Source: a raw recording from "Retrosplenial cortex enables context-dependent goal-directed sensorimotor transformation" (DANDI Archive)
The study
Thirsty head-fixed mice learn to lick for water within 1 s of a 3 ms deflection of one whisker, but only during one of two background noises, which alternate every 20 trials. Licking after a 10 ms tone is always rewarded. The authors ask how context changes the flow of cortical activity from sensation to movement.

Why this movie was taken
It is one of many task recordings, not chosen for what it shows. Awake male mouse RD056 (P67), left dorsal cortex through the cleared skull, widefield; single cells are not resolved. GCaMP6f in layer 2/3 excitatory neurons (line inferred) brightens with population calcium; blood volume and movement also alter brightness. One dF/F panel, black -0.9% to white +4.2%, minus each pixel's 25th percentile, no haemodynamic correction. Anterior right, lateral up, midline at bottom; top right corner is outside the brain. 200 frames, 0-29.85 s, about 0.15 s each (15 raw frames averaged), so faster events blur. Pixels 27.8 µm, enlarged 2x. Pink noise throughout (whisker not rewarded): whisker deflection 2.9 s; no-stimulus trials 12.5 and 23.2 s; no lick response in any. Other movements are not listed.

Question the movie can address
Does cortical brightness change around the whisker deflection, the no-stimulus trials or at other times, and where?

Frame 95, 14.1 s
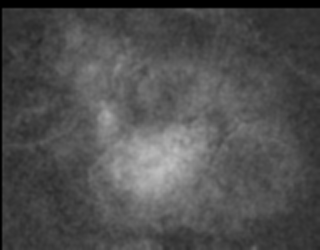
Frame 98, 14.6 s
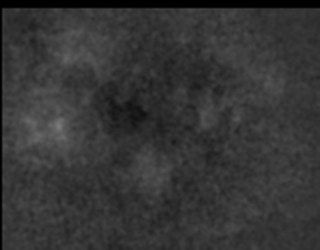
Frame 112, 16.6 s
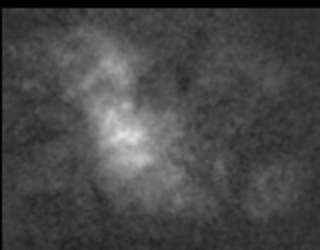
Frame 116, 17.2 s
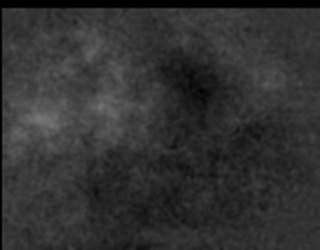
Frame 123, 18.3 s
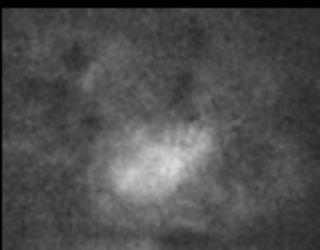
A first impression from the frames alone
A pair of compact posterior foci switch on together. Seen: at 16.2 s two small, separate, sharp-edged foci brighten together over a quiet cortex and are fading by 16.4 s. They are among the most compact non-linear events in the movie, and no vessel edges accompany them. Known: primary and higher visual areas each hold a map of visual space and are linked retinotopically. Inference: matched points in two visual maps may have fired together, after an eye movement, a local visual event or spontaneous excitation. They come about 0.4 s before the oblique burst at 16.6 s, so they could also be a precursor.

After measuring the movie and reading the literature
Two small posterior spots flash together once
Once in six half-minute movies, an awake mouse with no recorded stimulus showed two small spots of brain activity, probably in visual areas beside primary visual cortex, lighting up together for about half a second; whether they were linked or coincided by chance is not settled.

What cannot be tested comes first: there is no visual-field map, eye video, blood correction or unaveraged recording here, and the calcium-blind control turned out to be uninformative at one of the two sites.

What is seen is one event, in one of six movies. At 16.2 s two small round spots in the posterior left cortex peak in the same 0.15 s frame, 1.8% and 1.5% above their surroundings, while the rest of the cortex is at baseline, and fade over about half a second without moving. Brightness between them falls to under a third of either peak. Movement measures that flag visible movement frames are low; no vessel edge lies at either site; no repeated frame, saturation or local noise excess explains them. The subtracted baseline is constant in time and could not create a brief pair. Averaging 15 frames could hide a sequence and make near-simultaneous events look simultaneous; the posterior spot may lead by a frame. Smoothing and skull blur set a lower limit on spot size.

The first reader proposed matched points in primary and higher visual cortex. Slow correlations in two sessions of this mouse outline a disc, probably primary visual cortex, with both spots on its lateral rim. The disc has no focus of its own during the event. With the event removed, the sites share slow activity (0.77 and 0.79), and after removing the disc's signal the posterior site correlates best towards the anterior one in both sessions. But the ring is nearly as high elsewhere in the second session, the midpoint correlates as strongly, and finer-scale pairing is not above chance. This supports one shared lateral visual network, not a point-to-point link. Area names are inference.

It has not been shown to repeat: 0 of 5 other movies above chance, with adequate sensitivity in only two. A dimmer row of spots in the same mouse has similar spacing, but 37% of random placements fit as well. Chance overlap remains serious, because single spots occur in 22 other frames of the posterior window. The precursor idea fails: comparable rises follow 27% of random frames.

The passages read in the source paper do not describe it. The nearest paper opened shows drug-induced primary visual events appearing synchronously at matched places in higher areas. What is left is a single small natural event. I put about 60% on linked co-activation of neighbouring lateral visual areas and 30% on chance.

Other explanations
(1) Chance overlap of two independent local events, ~30%: a check gives about 8 separate events at visual-belt sites (about 14 with more lateral sites), so my hand estimate is 0.14-0.45 same-peak pairs by chance somewhere; for events as strong as these (about 4) it is ~0.03. The pair was also chosen after the fact. (2) Matched visual-field points in V1 and a higher area (first reader), ~20%, overlapping with the main reading: no focus in the V1-like disc at 108-111 (maximum 0.33; movie median of frame maxima 0.37), unless the posterior spot is on V1's edge. (3) Saccade, light change or other visual event as cause, ~20%, compatible with the main reading and untested: PMC10506534 finds only a small fraction of L2/3 cells saccade responsive. (4) Aberrant GCaMP-line event, <5%: reported events exceed 10% dF/F and are mostly anterolateral. (5) Blood, vessel or movement, ~5%: fast rise, round shape and low motion energy argue against, but no haemodynamic correction and no usable GFP test. (6) Precursor of the 16.6 s burst: comparable rises follow 27% of random frames; the weaker same-mouse event was not followed by one by that criterion, although a broad band is visible in its next frames. Not supported.

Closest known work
PMC5550430 (Rossi 2017; opened, passages), nearest: V1 foci with synchronous foci at matched places in higher visual areas; same: discrete synchronous visual foci under widefield GCaMP; differs: drug-induced, ~125-175% dF/F, V1 focus present, retinotopy measured. What is left as new is only one small undrugged event with no V1-disc focus. PMC5218535 (opened, passages): maps of LM, RL and other areas; no spontaneous pairs. PMC10506534 (opened, passages): saccade-responsive cells in visual areas; cells, not foci. PMC5604087 (opened, passages): aberrant GCaMP events; larger, mostly elsewhere. PMC12436497 and PMC4322716 (search openings only): RL visual/whisker correspondence; human homotopic spontaneous correlations. From memory, not found and unread: Mohajerani 2013, Matsui 2016 on spontaneous co-activation.

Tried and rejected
Centre-surround correlation outside the event: r=0.31, frac of random pairs at least as high 0.047, but 0.24 here and 0.14 in the second session with position tolerance. Recurrence template in the same mouse: 37% of random placements as good. The same template without shape criteria scores 23 frames in the GFP movie and 31 in RD054, so it is non-specific. Absence in GFP, RD049 and RD054: withdrawn after spike-in showed the detector blind at the posterior site. Precursor reading: base rate too high. Session registration: best shift 0,0 at r=0.30, a weak match, so it does not explain the 6-8 px offset of the weaker pair. Uniqueness as the most compact events: rejected.

